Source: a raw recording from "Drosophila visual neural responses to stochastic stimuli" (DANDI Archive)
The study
The authors alter ion channel expression in single cell types of the fly's motion-detection circuit and ask how the timing of excitatory and inhibitory inputs relates to the speed tuning of motion detection. Mi4 is an inhibitory medulla input to the direction-selective T4 cells, which respond to moving light edges.

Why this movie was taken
It is one of many recordings, from control and manipulated flies, made to measure the responses of individual cell types to visual stimuli; nobody chose it for what it shows, and it may be uneventful. A living female Drosophila with RNAi against the calcium channel cacophony in Mi4 (Mi4_GC6f_cacRNAi) is imaged in the optic lobe by two-photon microscopy (930 nm excitation). Mi4 neurons carry GCaMP6f, brighter when calcium rises. One fluorescence panel; fixed contrast, gamma 0.9, 1 px smoothing, enlarged 2x. The clip is an excerpt (raw frames 2535-3314 of 11577), 4 raw frames averaged per movie frame, 195 frames over 0-59.69 s, about 0.31 s apart. Times assume 13 Hz; the series header says 3 Hz, taken to be an error. Averaging hides faster changes. The session used visual stimuli, but what was shown and when is not stored. Frames appear already motion-corrected, which can leave black margins and jumps; bleaching is not corrected. Horizontal stripes or uniform flicker are probably stray stimulus light. Scale and orientation unknown.

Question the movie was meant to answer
Does the Mi4 calcium signal change over time in this fly and, if so, where, when and how fast?

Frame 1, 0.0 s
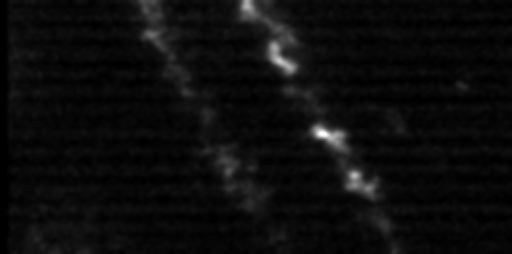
Mi4 neurons repeat once per visual column in the fly medulla, each with arbors in distal layers and again in layer M10, where they contact T4 dendrites. From other work, Mi4 depolarises to light increments with a comparatively slow, sustained response and releases GABA, supplying T4 with delayed inhibition on one side of its receptive field. Voltage-gated channels admit calcium as the cell depolarises, and cacophony, the fly Cav2 channel, normally couples that entry to transmitter release. Here RNAi targets cacophony in Mi4, so GCaMP6f tests how much calcium signalling remains and how quickly it rises and falls; how complete the knockdown is cannot be seen.

The arbors lie in two roughly parallel bands, probably two medulla layers cut across many columns. One band carries compact, strongly fluorescent clumps separated by weak stretches, as expected of boutons or arbors from neighbouring columns, while the other is dimmer and more diffuse. Several clumps already stand out, but one frame cannot say whether they hold more calcium, express more GCaMP6f or simply lie better in focus. Their brightness is therefore a starting point: a calcium response would have to appear as change in the same arbors, and the stimulus at this moment is unknown.

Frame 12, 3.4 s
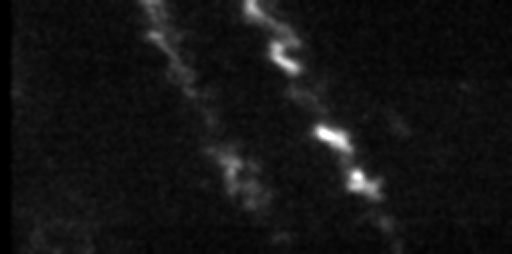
Mi4 calcium probably rises twice in this interval, first mainly in one clump and then more widely. The two-lobed clump's GCaMP6f signal climbs by more than half between 0.6 and 1.5 s and then partly subsides. The middle arbor gains more slowly, about a fifth by 2.5 s, and then steepens: by 3.4 s its whole length is roughly half brighter than at the start, including the half that had been dimmer. The two-lobed clump brightens again with it, as does the diffuse stretch of the dimmer layer facing them, while the hook-shaped clump gains less and the weak stretches between clumps change little.

If this is calcium, depolarisation probably opened channels left by incomplete knockdown, or channels other than cacophony, letting calcium in faster than it was cleared. The background stripes vanish and the background lifts at 3.4 s, so the light on the screen has probably changed and could have driven the cells, although the climb had just begun by 3.1 s. The added background is far smaller than the gain in the clumps. The arbors also shift slightly, so tissue movement could contribute.

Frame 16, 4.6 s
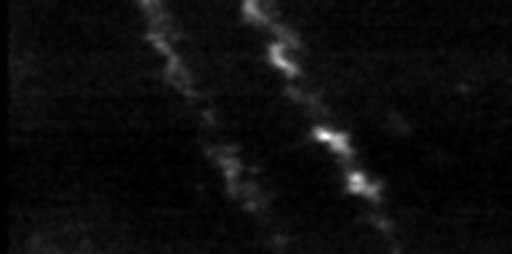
Calcium in the Mi4 arbors probably peaks near 3.7 s and then falls, so the rise noted at 3.4 s now looks like a brief transient. At 3.7 s the middle arbor is strongly fluorescent along its whole length and the two-lobed clump reaches about twice its starting level. Both are still bright at 4.0 s and then lose roughly a third of their signal by 4.6 s, the two halves of the middle arbor falling together. The hook-shaped clump peaks at 3.7 s too, but less strongly, and drops by a third. The diffuse stretch of the dimmer layer facing the middle arbor rises and halves with the same time course, as expected if the same cells arborise in both layers.

Probably the cells repolarise, calcium entry drops, and pumps, exchangers and buffers clear the remainder within about a second; GCaMP6f unbinding also slows the visible fall. The background returns to its usual level at 4.0 s, while the clumps are still near their peak, so stray light did not make the transient. The stripes stay absent, so the altered light continues while calcium falls. A small focus shift remains possible.

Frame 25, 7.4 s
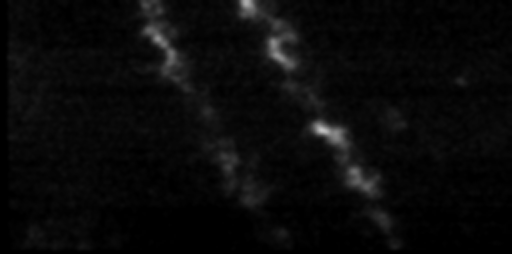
Mi4 calcium probably keeps sinking, to below where it began, with no second rise in the clumps that brightened earlier. The middle arbor dims until about 6.5 s, apart from a slight bump at 5.8 s, and then nearly levels off. The two-lobed clump fades in small steps, and the hook-shaped clump declines as well. By 7.4 s all three carry about 20-30% less GCaMP6f signal than at the start of the movie.

Because the signal undershoots, this is not just slow clearance of the transient's leftover calcium, and GCaMP6f, which usually unbinds within well under a second, cannot explain it. Mi4 probably held some calcium at the start, and its drive has now dropped. In other work Mi4 membrane potential follows luminance (PMC8891015), so darker moments in an altered stimulus, or adaptation to it, could do this. Bleaching or focus drift could also contribute.

In the dimmer layer, one stretch of arbor is brighter at 7.4 s while a neighbouring stretch fades. Opposite changes could mean different columns are active, but arbor outlines also sharpen and change shape in both layers, so a focus shift is at least as likely.

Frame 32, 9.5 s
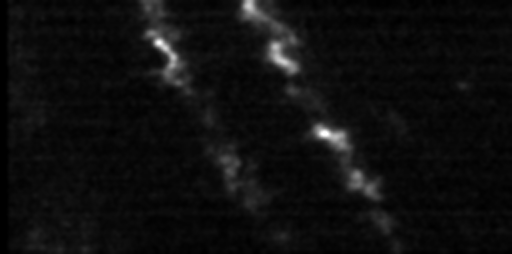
Calcium in the Mi4 arbors probably begins a second, slower rise, this time most clearly in the dimmer layer. The stretch of arbor there that had brightened at 7.4 s fades by 7.7-8.0 s, so that change was brief. It then strengthens from 8.6 s and is brightest at 9.5 s, having gained more than half in about a second. In the strongly labelled band, the brighter half of the middle arbor recovers by 8.6 s. The hook-shaped clump and the arbor beyond it, which face the brightening stretch, gain together from 8.9 s. The two-lobed clump stays low until 9.2 s and only begins to recover at 9.5 s.

Gradual depolarisation of some Mi4 cells could explain this uneven pattern, with calcium entry again outpacing removal. The stripes return from 8.3 s and the background becomes steady without getting brighter, so the light on the screen has probably changed back, and the recovery follows that change rather than added stray light. Sharper outlines in the dimmer layer at 9.5 s leave a focus shift possible. Matched timing in facing stretches would fit cells with arbors in both layers.

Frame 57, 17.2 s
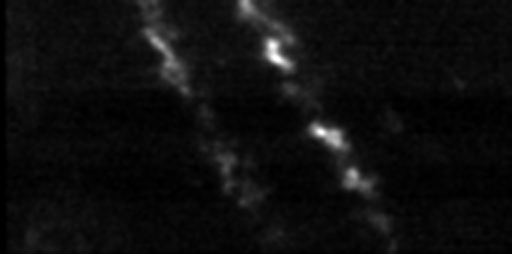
Calcium in the strongly labelled Mi4 arbors probably rises to a shared high near 14.5 s and falls back, with each clump following its own course. The two-lobed clump climbs first, from about 10.8 s, nearly doubles by 14.5 s and has lost that gain by 17.2 s. The middle arbor dims by 11.1 s, strengthens to 14.5-15.1 s and has declined to near its earlier level by 16.6 s. The hook-shaped clump rises slowly by about a quarter, is highest near 15.1 s and stays fairly high. The diffuse stretch of the dimmer layer facing the middle arbor rises and falls with it.

The rise noted at 9.5 s in the other stretch of the dimmer layer peaks at 9.8 s and eases slowly; at 17.2 s that arbor is still clearly brighter than before 8.6 s. A sharper outline there until about 13 s means better focus may account for part of it.

Staggered depolarisation of neighbouring columns could produce this pattern. The stripes vanish at 13.5 s, and the middle arbor gains within a second of that change, as it did at 3.4 s, which hints that the screen drives it. The clumps are bright while the background is no higher on average, so stray light is a poor explanation.

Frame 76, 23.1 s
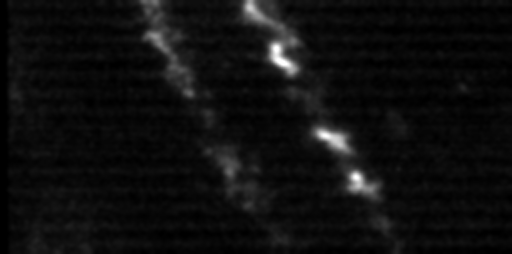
Mi4 calcium in the strongly labelled band probably dips and then climbs again, this time in all three main clumps. Each is lowest near 17.5 s, after losing about a quarter of its GCaMP6f signal, and recovers by about 20.3 s as the stripes return at 18.5 s and the background steadies. The two-lobed clump slips back around 21.5 s and then gains most, mainly in one lobe, by 22.5 s. The hook-shaped clump is high from 22.2 s, and the middle arbor reaches about half above its trough by 23.1 s. The clumps therefore look more coordinated here than in the staggered pattern noted earlier.

A shared input that returns over several seconds could depolarise neighbouring Mi4 cells together, with local differences in channels or drive setting each clump's gain. The dimmer layer divides by column: the diffuse stretch facing the middle arbor climbs with it to 23.1 s, whereas the more strongly labelled stretch rises until 20.3 s and then falls back. The weak stretches between clumps hardly change. The background is steady during the climb, so stray light is a poor explanation. A common focus shift could move the clumps together but would not easily separate the two stretches of one layer.

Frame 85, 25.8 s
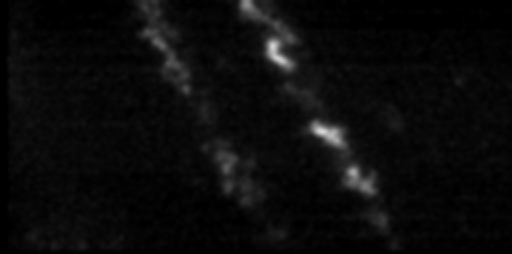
Calcium in the Mi4 clumps probably rises once more before it falls. When the stripes vanish at 23.7 s, the middle arbor, the hook-shaped clump and the diffuse stretch of the dimmer layer each gain about a fifth to a third, peaking near 24.3 s, while the two-lobed clump only recovers a dip it had made at 23.4 s. This is the third time, at intervals of about ten seconds, that the stripes give way to irregular background and the middle arbor brightens within a second. A repeating visual stimulus is now a likely trigger.

The fall that follows is shared but staggered. The two-lobed clump's stronger lobe dims first, by 24.6 s, until its lobes are nearly equal at 25.8 s. The middle arbor and the diffuse stretch stay high through 24.6 s and then lose about a quarter by 25.2 s; the hook-shaped clump follows from 24.6 s. Waning drive could let the cells repolarise, so that removal overtakes calcium entry at slightly different times in neighbouring columns. The background is briefly brighter at 24.3 s and ordinary during the fall, so stray light is not the main cause. The tissue shifts slightly around 24.9 and 25.8 s, so focus could exaggerate parts of it.

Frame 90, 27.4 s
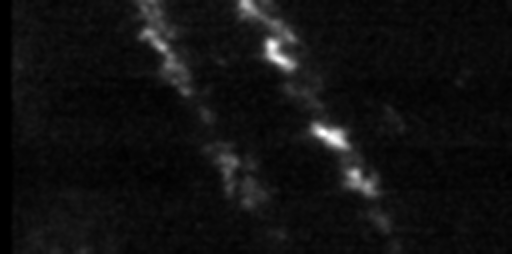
Calcium in the Mi4 arbors probably recovers after the fall noted at 25.8 s, most strongly in the middle arbor. That arbor regains GCaMP6f signal by 26.2-26.5 s, dips at 26.8 s, and by 27.4 s has gained about a third, more in the half toward the two-lobed clump. The hook-shaped clump gains about a quarter, and the two-lobed clump somewhat less. The dimmer layer joins in: its more strongly labelled stretch brightens by more than half, together with the arbor beyond the hook that faces it, and the diffuse stretch gains about a quarter.

Renewed depolarisation could raise calcium entry above removal in several columns, while the irregular background suggests the stimulus is still running. The brief dip is more likely a focus shift than calcium clearance, because arbor outlines soften with it and the tissue keeps moving. That motion also makes the last drop at 25.8 s less secure as a sign of repolarisation, and better focus may account for part of the recovery.

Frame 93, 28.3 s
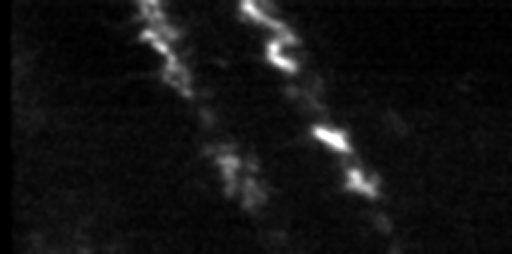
Mi4 calcium probably keeps rising, now across both layers and in every main clump. From 27.4 to 28.3 s GCaMP6f signal climbs in each frame: the middle arbor gains about a fifth until it is strong along almost its whole length, the hook-shaped clump a little less, and the two-lobed clump about a third. The arbor beyond the hook and the dimmer layer gain most, by roughly half. The climb continues the recovery that began at 26.8 s, so the whole rise takes about 1.5 s and is not a single step.

Depolarisation shared by several columns, opening whatever calcium channels remain, would fit this. It comes nearly five seconds after the stripes vanished, so if the screen is the cause, a later part of the stimulus is responsible and not only its onset. The background hardly changes, so stray light is unlikely. The clumps' brightest parts are near saturation, which hides some of their gain and may explain why the dimmer layer appears to gain more. Arbors soften at 27.7 s and sharpen afterwards, so returning focus may add to the increase.

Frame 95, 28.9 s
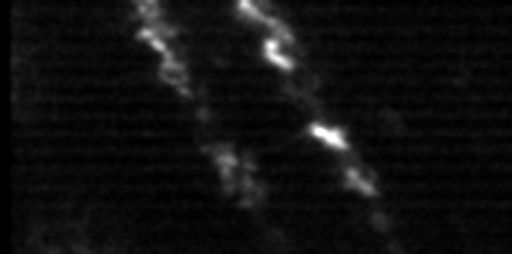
Calcium in the two-lobed Mi4 clump probably falls again within about 0.6 s, so its part in the rise at 28.3 s was brief. Its upper lobe dims most by 28.6 s, and both lobes are weaker by 28.9 s. The middle arbor beside it stays strong along its length, with only a slight loss where its halves meet, and the hook-shaped clump changes little. The dimmer layer slips back modestly.

The neighbours may therefore share a fast onset but differ in how long calcium entry outlasts removal: the middle arbor's cell may stay depolarised while the two-lobed clump's cell repolarises. This resembles 23.4-25.8 s, when the two-lobed clump also let go first. The stripes return, but stray light would add signal rather than remove it from one clump. The two-lobed clump also changes shape as the tissue shifts slightly, so a local focus change could account for part of its loss; the middle arbor's brightest parts may be too near saturation to show a small fall.

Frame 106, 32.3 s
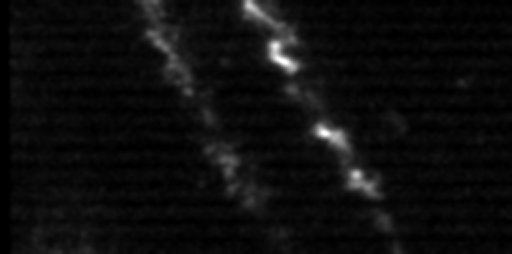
Calcium in most Mi4 arbors probably declines over about three seconds, so the rise at 28.3 s outlasted the two-lobed clump's brief response but was not held. The middle arbor loses roughly a third of its GCaMP6f signal by 32.3 s, most in the half toward the two-lobed clump, while the other half stays brighter. The more strongly labelled stretch of the dimmer layer falls by nearly half. The arbor beyond the hook, which faces that stretch, holds until 31.1 s and then drops. The hook-shaped clump loses only a little. The two-lobed clump does the opposite: it stays low until 30.5 s and then recovers by about a quarter, mainly in its upper lobe.

Waning depolarisation in some columns and renewed drive in the next could explain the opposite trends, each cell balancing calcium entry against removal separately. The stripes are present and the background is steady throughout, so stray light did not cause them, and bleaching would not spare one clump. A tilting focus could contribute: a spot sharpens in the weak stretch beside the hook-shaped clump, so the two-lobed clump's gain is less secure.

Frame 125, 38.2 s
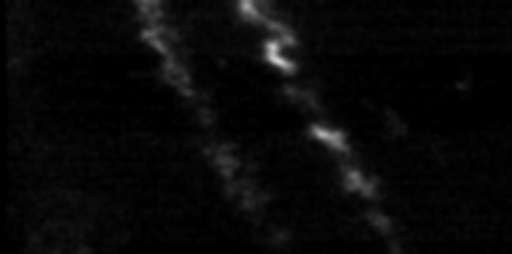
Calcium in the middle Mi4 arbor probably makes a brief rise and fast fall, followed by a slower decline in all three main clumps. As the stripes vanish at 33.8 s, the middle arbor gains about a fifth by 34.2 s, including the half that had faded by 32.3 s. The diffuse stretch of the dimmer layer that faces it rises with it. Both then lose about a quarter or more by 34.8 s. The two-lobed clump gains only slightly and falls with them, and the hook-shaped clump slips from its high at 33.5 s. From 35 s the middle arbor and the two-lobed clump sink further, to about a third below their levels before the rise, while the hook-shaped clump loses less.

This is the fourth brightening of the middle arbor within a second of the stripes vanishing, and the intervals are near ten seconds, so a repeating stimulus that depolarises its cell is likely. The following decline resembles the undershoot of 4.6-7.4 s and could mean that drive stays below its starting level for the rest of the stimulus. The background is not brighter than before at 34.2 s and falls only afterwards, so stray light explains little. Softer outlines and small tissue shifts leave focus drift possible, especially for the two-lobed clump.

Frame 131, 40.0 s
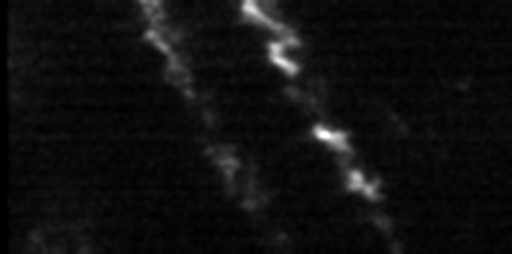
Mi4 calcium probably recovers in several columns, ending the downward drift noted at 38.2 s. The climb starts at 39.1 s, when the stripes return and the background steadies, and jumps at 40.0 s. By then the middle arbor has gained more than half, mostly in the half toward the hook-shaped clump. The two-lobed clump has nearly doubled; its fainter lobe begins with the middle arbor, and its upper lobe follows from 39.7 s. The hook-shaped clump gains modestly, and the arbor beyond it by about half. The dimmer layer brightens too, by roughly 40% in both its main stretches.

Renewed depolarisation over about a second, once a stimulus that had held the cells down has ended, could let calcium entry overtake removal in most of these cells. A similar recovery followed the return of the stripes near 8.3 and 18.5 s. The background level does not rise enough to explain it. The tissue shifts slightly and the lobes sharpen, so returning focus could contribute, mainly to the last step, in which both layers brighten at once.

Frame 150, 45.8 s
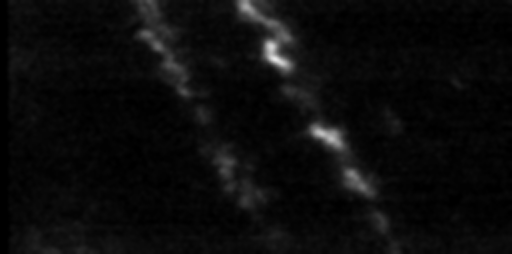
Calcium in the middle Mi4 arbor probably falls within about two seconds of its rise at 40.0 s, and a second, more widely shared rise follows. GCaMP6f signal drops most in the half toward the hook-shaped clump by 41.8 s, and the two-lobed clump dims with it. At 43.7 s the stripes vanish. By 44.0-44.3 s the middle arbor has gained about a third along its length, and the two-lobed clump and the diffuse stretch of the dimmer layer about a fifth to a third. The hook-shaped clump climbs more slowly and peaks latest, near 45.2 s, and the dimmer-layer arbors facing it peak then too. All are lower at 45.8 s.

The brightening again begins within a second of the stripes vanishing, about ten seconds after the previous time, as expected for a response to a repeating stimulus. Calcium entry seems to last longest in the hook-shaped clump's cell. The background is darker than usual at 44.3-44.6 s, while the middle arbor is bright, so stray light did not produce the rise. Column-by-column agreement between the two layers would be hard to obtain from a simple focus shift, although the two-lobed clump's lobes blur together from 44.9 s.

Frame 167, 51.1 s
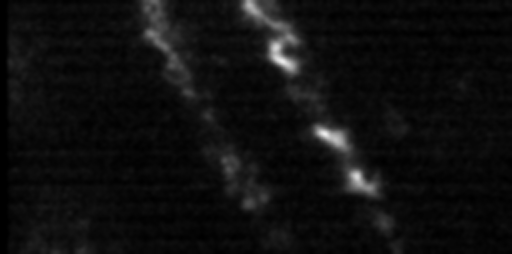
Mi4 calcium probably falls slowly for about two seconds, continuing the decline at 45.8 s, then rises again in all three main clumps and in the dimmer layer. GCaMP6f signal is lowest around 47.7-49.2 s, about a third below its level before the last stimulus in the middle arbor and the two-lobed clump. The two-lobed clump begins to recover first, gradually from about 48.6 s. The hook-shaped clump jumps at 49.8 s and is strong by 50.2 s. The middle arbor climbs steadily to 51.1 s, when the hook-shaped clump has already slipped back a little. The dimmer layer regains more than half of its lowest signal.

Returning depolarisation could start calcium entry in several columns within one to two seconds, with cells differing in when entry overtakes removal. The recovery again follows the return of the stripes, at 48.9 s, as it did near 8.3, 18.5 and 39.1 s. A low level during the irregular light and recovery during steady light would fit drive that is reduced for much of each stimulus.

The background is brightest at 48.3-48.6 s, while the clumps are dim, and ordinary during the rise, so stray light cannot explain it. Outlines sharpen by 49.2 s, before the main gain, so refocusing alone is less likely.

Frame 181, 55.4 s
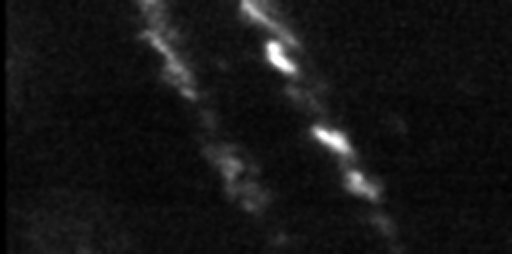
Calcium probably rises again in two steps, the first and clearest at 54.2 s. After a small dip at 51.4-51.7 s, the middle Mi4 arbor and the two-lobed clump recover by 52.0 s and then change little. At 54.2 s, in a single frame, the middle arbor gains about 40%, the two-lobed clump about a quarter, and the diffuse stretch of the dimmer layer about 40%; the hook-shaped clump gains only about a tenth. The two-lobed clump has lost its gain by 55.1 s, while the middle arbor stays raised. By 55.4 s the hook-shaped clump brightens too, and the middle arbor is strong along its whole length.

The first step falls exactly where the stripes vanish for the sixth time, and the background level does not change in that frame. A rapid depolarisation evoked by the stimulus, strongest in the middle arbor's column and shared by its facing dimmer-layer arbor, is therefore the best explanation.

The second step is less secure: the background is at its brightest at 55.4 s, the hook's fainter arm blurs and the two lobes merge. Stray light and a focus shift therefore probably add to it.

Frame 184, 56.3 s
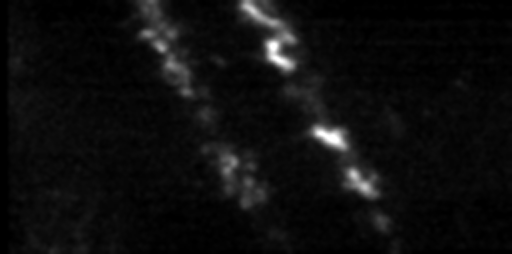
Calcium in the middle Mi4 arbor and the hook-shaped clump probably stays high, with no clear new rise or fall over this second. Both keep strong GCaMP6f signal while the background darkens by 55.7 s and stays low. Stray light therefore did not produce most of the middle arbor's gain at 55.4 s, which makes that rise more secure. Depolarisation that continues to balance calcium entry against removal could hold this level, although near-saturated cores would hide a small decline.

The other changes look like returning focus. The hook's fainter arm reappears, the two lobes of the neighbouring clump separate again, and the dimmer layer resolves into small spots, probably individual varicosities, by 56.3 s. The two-lobed clump dims at 55.7 s and then regains signal as it sharpens, so this is weak evidence for calcium entry in its cell. Sharpening in both layers at once fits a tissue shift better than simultaneous activity in separate columns.

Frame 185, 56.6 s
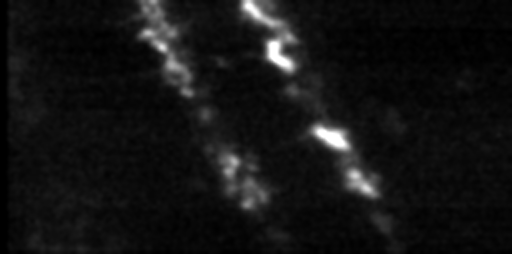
Calcium probably rises sharply within about 0.3 s in every Mi4 arbor in view, so the plateau noted at 56.3 s was not a ceiling. The dimmer layer gains most, with GCaMP6f signal up by roughly half in both its more strongly labelled and its diffuse stretches. The arbor beyond the hook gains about a third. The middle arbor and the hook-shaped clump gain about a fifth, and their brightest parts are saturated, so their true increase is larger. The two-lobed clump gains about 15%.

Extra depolarisation shared by many columns, on top of a sustained one, could let calcium entry outrun removal in both arbors of each cell. It comes about two seconds after the stripes vanished, so a later part of the same stimulus may be the trigger. The background stays near its usual level, far too little to explain the gain. Focus is a more serious alternative: even the weak stretch beside the hook brightens and shows a spot, and the dimmer layer had begun to resolve into small spots just before. A tissue shift could therefore have added to a real rise, and one frame cannot separate the two.

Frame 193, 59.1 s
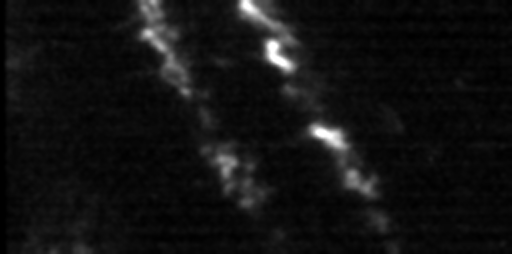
Mi4 calcium probably reaches its highest level of the movie and then begins to fall. After the step at 56.6 s the middle arbor, the two-lobed clump and the diffuse dimmer-layer stretch keep rising to 57.2 s, when that stretch carries more than twice its usual GCaMP6f signal. All three dip by 57.5-57.8 s. The middle arbor rebounds at 58.2 s, but the two-lobed clump does not and is about 40% below its peak by 59.1 s. The hook-shaped clump, the arbor beyond it and the dimmer-layer stretch facing them peak later, at 58.2 s, and then fall, the hook-shaped clump least.

Depolarisation shared at first, then waning at different times, could let removal overtake calcium entry column by column. The fall continues as the stripes return at 59.1 s. Saturated cores hide part of the clumps' peaks, and shifting outlines mean focus may exaggerate the changes. However, facing stretches of the two layers share their peak times, which a simple focus shift would not readily produce. A thin neurite runs from the middle arbor toward the dimmer layer, fitting one cell with arbors in both layers, although the far end cannot be traced.

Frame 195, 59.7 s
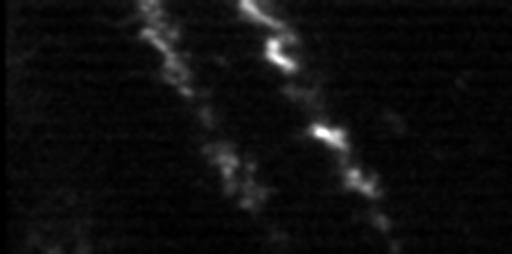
Calcium in the Mi4 arbors probably keeps falling in both layers. The middle arbor loses roughly a seventh of its GCaMP6f signal from 59.1 to 59.7 s, most in the half toward the two-lobed clump, and the hook-shaped clump about as much as its bright core narrows. The arbor beyond the hook and the dimmer layer lose about a quarter. The two-lobed clump, which fell earlier, stays level. The stripes are back and the background is steady, so loss of stray light is unlikely; drive is probably waning as the stimulus ends, though a focus shift may add.

Over the minute the stripes vanished six times, about ten seconds apart, for about five seconds each. The middle arbor rose each time, by about 20% on average within the next 0.6 s, and so did the diffuse arbor facing it. What followed varied: often a fall below the earlier level, but larger late rises at 28.3 and 57-58 s. Calcium signalling therefore probably persists despite cacophony RNAi and is at least partly driven by a repeating stimulus. How much it is reduced cannot be judged, because neither the stimulus nor the residual channel level is recorded.

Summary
Mi4 neurons repeat once per visual column and release GABA onto the base of T4 dendrites (PMC5435463, PMC6338461). Depolarisation opens calcium channels in their arbors, pumps and buffers then clear the calcium, and GCaMP6f reports the balance. Here, cacophony, a channel that normally couples calcium entry to transmitter release, is targeted by RNAi.

The stray light gives a hidden clock. Six times, beginning at 3.4, 13.5, 23.7, 33.8, 43.7 and 54.2 s, the steady stripes gave way for about five seconds to an irregular background, probably a repeating stimulus. Each time, calcium rose within about a second in the middle arbor and in the diffuse stretch of the dimmer layer facing it. The largest onset response, at 3.7 s, was followed by a fall to 20-30% below the starting level by 7.4 s. Similar sinking followed the onsets near 14, 34 and 44 s, with recovery around or after the return of the stripes. In two epochs calcium climbed again later: both layers peaked at 28.3 s, and at 57-58 s they reached the movie's maximum, more than twice the usual level in the dimmer layer. Signal was then falling as the movie ended. Most arbors ended at or above their starting level, so bleaching was not dominant.

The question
Yes, the Mi4 calcium signal changes over time. It changes in the clumps of the strongly labelled band and, matched by column, in the dimmer layer. At the six onsets the middle arbor gained about 22% on average within 0.3-0.6 s, and its facing dimmer-layer stretch about a third; steps this large at these times are unlikely by chance (about 1 in 200 when the record is shifted in time). The two-lobed clump followed less evenly, and the hook-shaped clump showed no reliable onset response. Rises took about 0.3-2 s and falls one to several seconds; averaging hides anything faster. Stray light cannot explain this, since the background was unchanged in the clear step at 54.2 s and darker than usual during the rise near 44.3 s. Focus shifts probably add to some steps, especially 55.4-56.6 s. Saturation hides part of the highest peaks.

Control Mi4 recordings from the same dataset show the same ten-second alternation in stray light and ten-second calcium rhythms in several clumps, some rising and some falling during it. Responses therefore persist under the RNAi, but differing contrast, focus and unknown stimuli prevent a comparison of size, so the effect of cacophony RNAi cannot be judged.

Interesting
1. Facing arbors in the two layers change together. After removing what the clumps share, the middle arbor still follows the diffuse stretch opposite it, and the arbor beyond the hook follows the more strongly labelled stretch opposite it. A thin neurite seen near the end runs between the layers. The likely reason is that one Mi4 cell or column supplies both arbors. Confidence is fairly high for the pairing, which uniform stray light or a simple focus shift would not produce, and moderate for single cells. Single-cell labelling would test it.

2. Calcium jumps at stimulus onset and then often drops below its earlier level until the light steadies. This could be adaptation, inhibition from the surround, or the particular sequence of light and dark, since Mi4 voltage follows luminance in other work (PMC8891015). Confidence is moderate, because two of the six epochs ended in large rises. Aligning the full recording to the stored stimulus would separate these.

3. Neighbouring clumps respond differently to what is probably one stimulus: at 28.9 s the middle arbor was strong while the two-lobed clump had already fallen, and the hook-shaped clump peaked last near 45.2 s. Different receptive-field positions could explain this, as could uneven knockdown. Confidence is moderate to low. Mapping each column's receptive field, with and without RNAi and with a calcium-insensitive marker, would test it.

